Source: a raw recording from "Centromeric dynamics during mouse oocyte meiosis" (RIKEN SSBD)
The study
A collection of confocal time-lapses of mouse oocytes in meiosis, made to follow SUMO, PIAS ligases, Sgo2 and PP2A at centromeres, and centromeric cohesion.

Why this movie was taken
It is one of at least four similar recordings of PP2A-B56, and was not chosen for what it shows. One oocyte expresses PP2A-B56-mNeonGreen (green, the fusion protein) and H2B-mCherry (magenta, chromosomes). No treatment or mutant genotype is stated, nor which B56 isoform is tagged. There are 234 frames, about 4.3 min apart, from 0 to 1002 min; time counts from the first frame, whose meiotic stage is not recorded. The field is 30 µm wide (0.068 µm per pixel). Each frame is a maximum projection of 10 planes 2.7 µm apart, so depth is lost and objects at different heights can overlap. Images are smoothed, with gamma 0.8 and one fixed contrast per channel for this movie, so a weak channel may show mostly background. Bleaching is uncorrected. Jumps of the whole field are probably microscope re-centring. Four frames are missing and appear black. There is no centromere marker.

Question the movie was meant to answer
Where is PP2A-B56 relative to the chromosomes, and do its location and level change over the recording?

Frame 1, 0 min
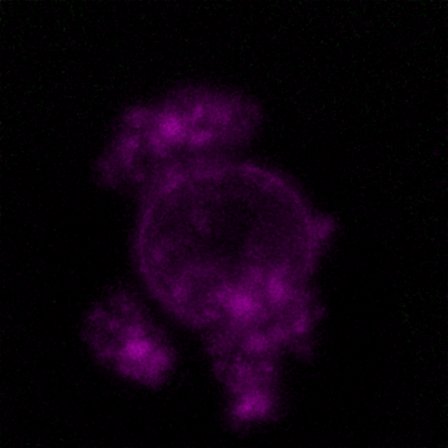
This is a mouse oocyte, a cell that arrests in prophase of meiosis I with its homologous chromosomes paired and held together by cohesin. In other work, separase cleaves arm cohesin at anaphase I, while shugoshin (Sgo2) recruits PP2A-B56 to centromeres. There the phosphatase keeps the cohesin subunit Rec8 dephosphorylated and so resistant to cleavage, and sister chromatids stay joined until meiosis II. PP2A-B56 also works at kinetochores, opposing Aurora kinases so that microtubule attachments become stable. The movie asks when and where the tagged phosphatase gathers on the chromosomes.

The oocyte now appears to be still in prophase, at the germinal vesicle stage or very close to leaving it. H2B forms a thin rim around a dark sphere about 11–12 µm across, most likely the large nucleolus-like body, with chromatin wrapped around it and diffuse clumps extending outward. This resembles the "surrounded nucleolus" arrangement of fully grown, competent oocytes. The brighter patches may be heterochromatin, and no separate condensed bivalents can be made out. PP2A-B56-mNeonGreen barely exceeds background and shows no enrichment on chromatin. What faint signal there is lies beyond the chromatin-bearing zone and is absent within it, as expected if a nuclear envelope still keeps the fusion out, although the envelope itself is unlabelled.

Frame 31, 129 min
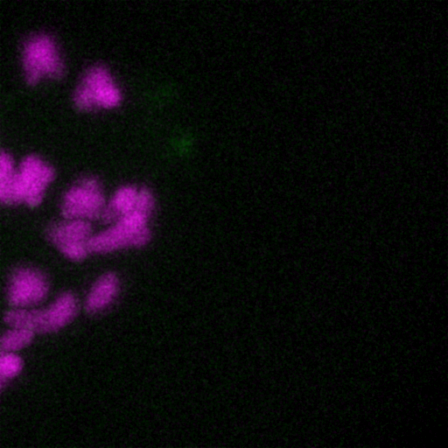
The oocyte has resumed meiosis I and broken down its germinal vesicle, probably between 17 and 26 min. PP2A-B56 is still kept out of the nuclear area at 17 min, appears weakly over the nucleolus-like body at 22 min, and at 26 min fills a round area about 23 µm across, the likely germinal vesicle, around the still-unpacked chromatin. It far outshines the surrounding cytoplasm, so the leaking envelope was probably joined by import or retention, or the organelle-free nuclear space simply holds more soluble protein. Most of this burst has dispersed by 34 min. By 43 min the H2B rim is gone and the chromosomes form one condensed mass about 12 µm across, as Cdk1-driven envelope breakdown and condensin-dependent compaction would produce. Bivalents become distinguishable by 65 min, then spread apart by 86–108 min. In other mouse oocytes, growing microtubules push chromosomes outward in early prometaphase, a likely cause here. No ordered metaphase plate has formed, and some bivalents now lie outside the field, so they cannot be counted.

PP2A-B56 forms only a few weak puncta on the bivalents by 90–129 min, without a clear centromeric pattern. A faint patch lies beside them by about 69 min and a second by about 99 min; both move with the chromosome group, so much of that shift is probably whole-cell or stage movement. They might be microtubule-organising centres or cytoplasmic aggregates; nothing here distinguishes these.

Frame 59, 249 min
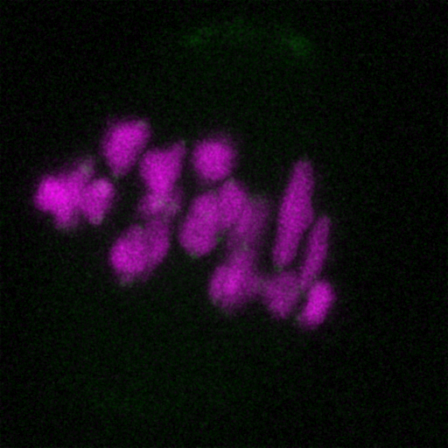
The oocyte has built a bipolar spindle, and many bivalents appear to be coming under tension on it. Scattered, rounded bivalents gather from 151 to 168 min, and by 189 min several are drawn into parallel rods. By 249 min they form a loose band, some about 7 µm long across it. Homologous kinetochores are probably pulled toward opposite poles while arm cohesin, holding the chiasmata, resists. Rounder bivalents may be end-on or not yet bioriented, so this is late prometaphase, not a tight metaphase plate.

PP2A-B56 gathers into small puncta on the bivalents, scattered and weak at 150–172 min and more numerous and brighter by 228–249 min, when some sit at bivalent tips. Pole-facing tips are where centromeres of stretched bivalents should lie, so this probably marks centromeric or kinetochore recruitment, though rising fusion levels could also reveal it.

The fusion also outlines the spindle, as a faint oval haze that encloses the bivalents by 228–249 min. The earlier patches become an arc that caps one end of this oval, about 12 µm from the band, so they are probably spindle-pole material.

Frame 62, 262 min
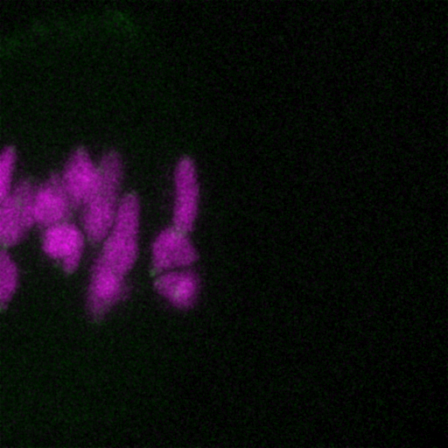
The oocyte is still in late prometaphase: its bipolar spindle keeps many bivalents stretched along the axis, with no sign of anaphase. Rods up to about 7–8 µm long and wedge-shaped bivalents with tapered tips suggest that poleward pull is still resisted by chiasmata and arm cohesion. Rounded bivalents remain, and those at the band's edge shift relative to their neighbours, so alignment is probably still being adjusted. The dark slit within the stack there at 262 min could simply lie between adjacent bivalents, and is not evidence of homolog separation.

The polar arc and the chromosomes shift together by roughly 8 µm, with slight tilting, which supports the idea that the arc belongs to the spindle pole. Without a cell landmark, drift or re-centring cannot be separated from spindle movement, and bivalents leaving the field are not lost.

PP2A-B56 does not clearly rise in these minutes, but discrete puncta lie on or beside many bivalents at 254–262 min, several at tips or pole-facing edges and two flanking the dark slit. Their number and repeated placement fit centromeric or kinetochore recruitment, although no marker confirms it.

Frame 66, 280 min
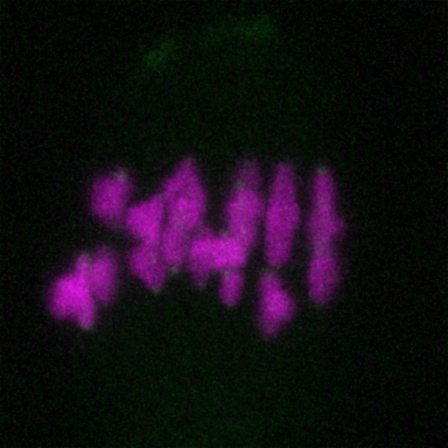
The oocyte remains in late prometaphase I, with many bivalents under tension on the spindle but not yet drawn into a tight plate. At 271–275 min several become spindle- or diamond-shaped, tapering toward both poles, as expected if homologous kinetochores are pulled apart while chiasmata hold. Others lie staggered along the axis, so the band still spans about 12 µm, and rounded ones persist.

PP2A-B56 now marks opposite tips of some of these bivalents, most clearly at 271 min. This two-ended pattern strengthens the case for recruitment at centromeres or kinetochores, although the signal stays faint and its level does not clearly rise.

The stacked bodies at the band's edge each taper separately at 271 min, one with faint puncta at both ends, supporting two neighbouring bivalents rather than separated homologs. The roughly 9 µm column there at 280 min is therefore probably an overlapping pair, and some earlier long "rods" may be too.

The polar arc, now patchier, shifts with the chromosomes, mostly after 275 min, probably through re-centring.

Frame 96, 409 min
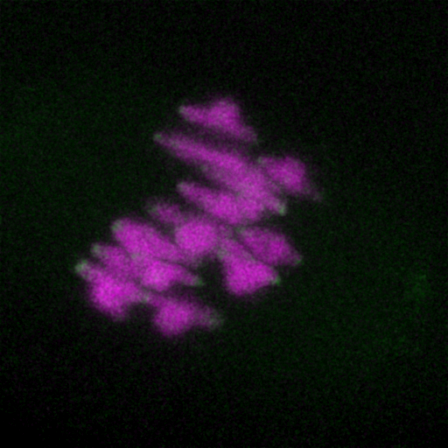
The oocyte has gathered its bivalents into a more compact band and turned the spindle, with no sign of anaphase. One bivalent, apparently the one already staggered at 301 min, sits about 9 µm poleward of the band at 323 min. It is closer by 344 min and back beside its neighbours by 366 min, as expected of late congression after an attachment is corrected. From 366 to 409 min the bivalents' common axis tilts by roughly 40–50°, and the oval haze of fusion that outlines the spindle, with pole material at its ends, swings with them. Re-centring cannot produce such a turn, so the spindle, or the whole oocyte, rotated.

PP2A-B56 builds up steadily on the bivalents, its signal above the surrounding spindle roughly tripling from 280 to 409 min while that surround rises only about 30%. Puncta at both pole-facing ends are already plain at 305–366 min and become caps on tapered tips by 387–409 min, with a weaker signal along the chromosome bodies. Mouse chromosomes are telocentric, so the capped tips are probably centromeres drawn poleward. This fits growing recruitment at centromeres or kinetochores, although rising fusion expression or clearer alignment could contribute.

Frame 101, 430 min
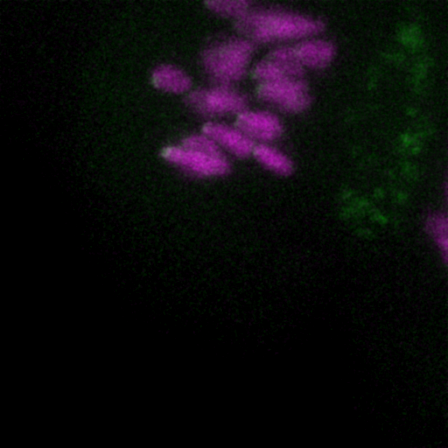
The oocyte has entered anaphase I. At 421 min stretched bivalents still hold together in a metaphase band, with PP2A-B56 on their pole-facing tips; by 426 min most have split into shorter bodies moving apart along the spindle axis. This near-synchronous release, within one frame, fits separase cleaving arm cohesin once the APC/C has degraded securin. Two bodies in mid-spindle still lie end to end, either a late pair or an overlap. By 430 min one homolog set sits near what is probably the cortex, where cytoplasmic background falls away, and the chromatin about 15 µm away is probably its partner, mostly out of view.

PP2A-B56 persists on some leading tips at 426 and 430 min, as expected if centromeric cohesin stays protected, though cohesin is not labelled. Its signal on the chromosomes above the surround nevertheless falls by nearly half from 421 to 430 min, more than H2B does.

The fusion also gathers in granules between the sets at 430 min. None were there at 426 min, although that region was then in view, so this is rapid new recruitment, probably to the central spindle. In mitotic cells, PP2A-B56 bound to the kinesin KIF4A acts there (PMC7108865).

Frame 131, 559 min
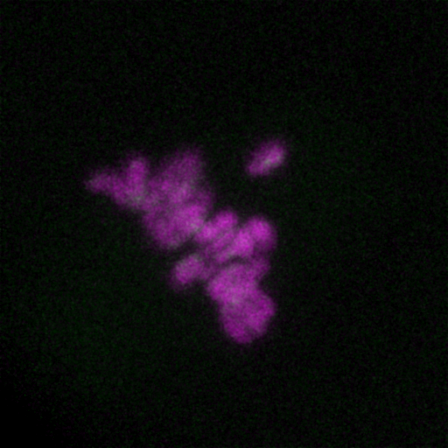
The oocyte has completed anaphase I and gone straight into meiosis II without rebuilding an interphase nucleus. One homolog set packs into a condensed mass at 452–473 min, loosens into separate bodies by 495 min, and by 559 min forms an irregular band about 16 µm long with one body roughly 5 µm off it. This fits dyads congressing on a new spindle, kept condensed by persistent or rising Cdk1 activity.

PP2A-B56 granules brighten between the two homolog sets until dozens of discrete foci cross the midzone at 439 min. By 452 min the fusion fills one intensely bright body, about 8–9 µm long and still about 8 µm at 495–507 min. The other chromosome set lies on its far side at 499–503 min, so this is most likely a central spindle compacted into the midbody between oocyte and polar body. It then leaves the field.

The chromosomes carry little PP2A-B56 meanwhile: leading-tip puncta fade and only a weak, even haze covers the packed mass at 452–477 min. In other mouse oocytes Sgo2, its recruiter, also leaves pericentromeres at meiosis I exit and returns by metaphase II (PMC12436617). Puncta reappear on separate dyads by 486–503 min, and the signal above the surround more than doubles from 516 to 559 min, which fits renewed recruitment.

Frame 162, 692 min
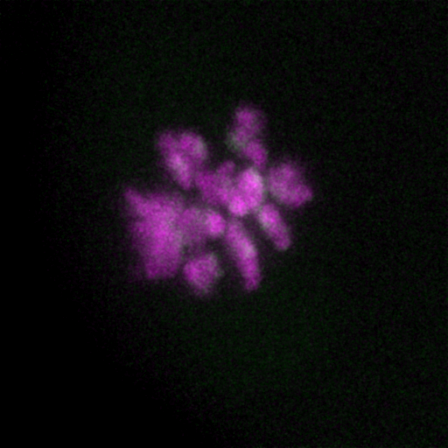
The oocyte draws its dyads into a metaphase II-like band, which then appears to swing toward an end-on view. The body lying off the band at 559 min is no longer separate at 581 min, when the dyads form a compact band about 14 µm long, so it has probably congressed. The band broadens at 602 min and opens by 628 min into a rosette about 14 µm across, with several dyads pointing outward. Spindle or whole-oocyte rotation explains this best, although loosened alignment could contribute: one dyad lies clear of the group at 649 min and is probably back at its edge by 671 min.

No two sets separate. This fits a metaphase II arrest, which Emi2 maintains in other mouse oocytes by inhibiting the APC/C.

PP2A-B56 keeps accumulating on the dyads, its signal there rising by about half from 559 to 692 min while the surrounding cytoplasm changes little. It covers whole dyads, with brighter patches within many of them and toward the inner ends of some outward-pointing ones. In an end-on plate of telocentric chromosomes, centromeres probably lie there, so this fits continued centromeric recruitment on top of a broader chromosomal pool.

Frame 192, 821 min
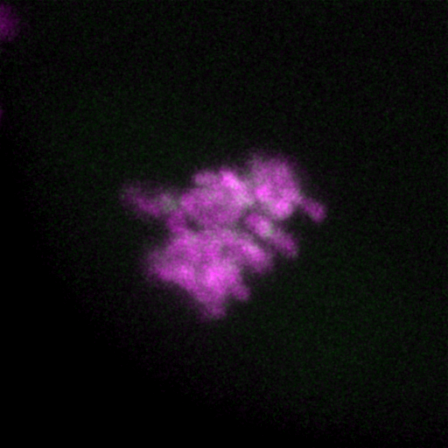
The oocyte keeps its dyads in metaphase II and rearranges them without separating sister chromatids. The rosette narrows by 714–735 min, and by 757–800 min many dyads lie as parallel rods about 4–5 µm long, side by side across the band. The spindle, or whole oocyte, has probably turned back toward a side view. If the rods follow the spindle axis, it lies roughly parallel to the presumed nearby cortex, as in other mouse MII oocytes. Protruding dyads keep changing position, so alignment is dynamic. At 821 min the group is a crowded mass, probably tilted again; overlap hides individual dyads.

PP2A-B56 continues to rise on the dyads, by about 40% from 692 to 821 min, and follows H2B along their length, with brighter patches often near the middle of rods and at the base of one protruding dyad. If telocentric sister chromatids have opened out from their joined centromeres, mid-rod signal marks the pericentromere, where cohesin must persist. H2B signal also rises by about a quarter, so crowding or continued expression may account for part of the increase.

Chromatin entering the field's edge at 821 min, about 14 µm away, may belong to the polar body; it is not evidence of anaphase II.

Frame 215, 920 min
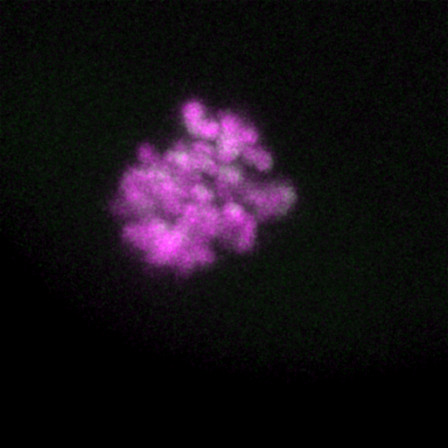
The oocyte still holds its dyads at metaphase II, more than five hours after they first formed a band, consistent with continued Emi2-dependent restraint of the APC/C. From 839 to 869 min the dyads make a side-view plate about 13–14 µm long, with chromosome arms projecting from both faces. The plate stands roughly perpendicular to the presumed cortex, so the spindle probably lies parallel to it. The plate then broadens from 886 min and, mostly between 903 and 920 min, opens into a rounded group about 12 µm across. No sister sets separate, so renewed tilting of the spindle or whole oocyte is more likely than anaphase, although some loosening of alignment cannot be excluded.

PP2A-B56 now covers the dyads broadly. It is brighter along parts of the plate's midline at 856–869 min, where joined sister centromeres should lie, and appears as patches on several inner dyads at 920 min. One dyad instead carries signal at its outer tip at 903–920 min, so centromeres do not all face inward. The overall level rises only slightly, by about 10–15%, much as H2B does, so accumulation is slowing.

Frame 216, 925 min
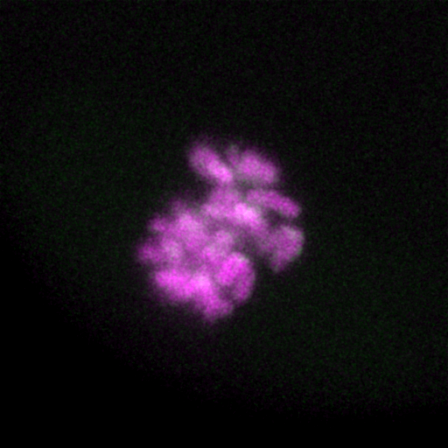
The oocyte keeps its dyads together in metaphase II while their orientations change within about four minutes. The group moves about 3 µm, and the cytoplasmic edge below it appears to move too, so most of this is probably whole-oocyte motion or re-centring. It also reshapes: a bent dyad at the rim becomes a straight rod about 3.5 µm long, and several dyads on that side now lie nearly parallel, while the outward-pointing dyad swings sideways. A further tilt of the plate combined with small shifts of individual dyads would explain this. The gap behind the two outermost dyads does not divide the chromosomes into two sets, so it is not evidence of sister separation.

PP2A-B56 persists at the outer edge of the swung dyad. It also stays at one end of a dyad whose two arms seem to diverge from that end, as expected if telocentric sisters remain joined at their centromeres. Overall level is unchanged.

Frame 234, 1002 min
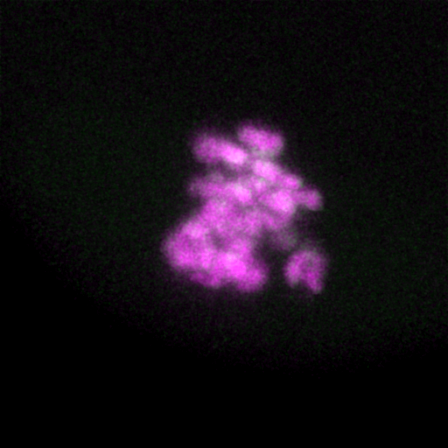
The oocyte ends the recording still in metaphase II, about seven hours after its dyads first formed a band, and no sister sets have separated. The plate turns edge-on again, with rods projecting from both faces at 950–976 min, then broadens by 1002 min, so the spindle or oocyte keeps tilting. Alignment is incomplete: a dyad touching the group at 976 min stands clear by 989 min, its centre roughly 5 µm from the plate's midline at 1002 min. It may have an unstable or uncorrected attachment, though tilt could exaggerate its distance.

The outlying dyad is horseshoe-shaped at 963 and 1002 min, and PP2A-B56 sits near its bend at 963 min. This fits telocentric sisters joined at their centromeres with arms apart, although its identity between frames is uncertain.

PP2A-B56 reaches its highest level on the chromosomes, about 10% above 925 min, and covers whole dyads with brighter patches. Above the surround, the signal is about three times its metaphase I peak, or a little over twice that peak relative to H2B. So it gathers before anaphase I, dips afterwards and accumulates again through metaphase II. Whether the broad late pool is centromeric cannot be told without a marker, and changing expression, chromosome overlap and bleaching leave its cause open.

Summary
The oocyte began in prophase I, its chromatin wrapped around what is probably the nucleolus-like body, with PP2A-B56 kept out of the nuclear area (0–17 min). At 26 min the fusion flooded an area about 23 µm across, probably at germinal vesicle breakdown, and had mostly dispersed by 34 min. Bivalents condensed, spread, then came under tension on a bipolar spindle from about 189 min. One off-plate bivalent rejoined its neighbours by 366 min, and the spindle or oocyte turned by about 44° by 409 min.

Anaphase I began between 421 and 426 min: homologs separated nearly together, as expected when separase cleaves arm cohesin. In other work, Sgo2-recruited PP2A-B56 spares centromeric cohesin, so sisters stay paired. The fusion meanwhile filled the midzone (430–439 min) and a probable midbody (452–507 min). The retained set condensed without rebuilding an interphase nucleus and formed a metaphase II-like band by 581 min. Dyads stayed there until 1002 min, tilting and shifting without visible sister separation, consistent with Emi2-dependent arrest. One dyad ended off the plate.

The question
Largely answered for level, partly for location. PP2A-B56 was absent from chromatin at 0 min and formed weak puncta on bivalents by 150–172 min. These lay at some tips by 228–249 min, at opposite ends by 271 min, and were pole-facing caps at 387–421 min; the signal roughly tripled from 280 to 409 min. It fell by more than half after anaphase I (lowest around 495 min), returned to its earlier level by about 559 min, and climbed to about three times the metaphase I peak by 1002 min, while the surrounding cytoplasm stayed nearly flat. In meiosis II it covered whole dyads, with brighter patches mid-rod and on parts of the plate's midline (856–869 min). Early tips and late patches fit centromeres, but without a marker, centromere and kinetochore cannot be separated. H2B also brightened late, and expression, bleaching and projection overlap limit these figures. Cohesin protection itself was not tested.

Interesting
1. PP2A-B56 appeared between the homolog sets within one frame (430 min), formed dozens of foci (439 min) and compacted into a body about 8 µm long with chromosomes on both sides (499–503 min). It may act in the central spindle and cytokinesis, where KIF4A binds PP2A-B56 in mitotic cells (PMC7108865). The enrichment is clear and recurs in the three sibling recordings; overexpression could exaggerate it. Co-image tubulin and a midbody marker, compare endogenously tagged B56 with mNeonGreen alone, and test a B56 mutant that cannot bind LxxIxE motifs.

2. PP2A-B56 left the chromosomes after anaphase I and then accumulated through metaphase II. Sgo2 is likewise displaced at meiosis I exit and reloaded later (PMC12436617), so a drop and return of its recruiter could explain this, though the broad late signal suggests another chromosomal pool or rising expression. The change is fairly certain, and two siblings that form a metaphase II plate share the late climb; the cause is unknown. Co-image Sgo2 and a centromere marker, and compare mNeonGreen alone.

3. PP2A-B56 filled the nuclear area at 26 min, then outlined the spindle as a faint oval with pole-capping arcs (228–421 min). The burst is clear and occurs in all siblings, but import, retention and organelle exclusion are not separated. Co-image an inert fluorescent protein, a nuclear envelope marker, tubulin and pericentrin.

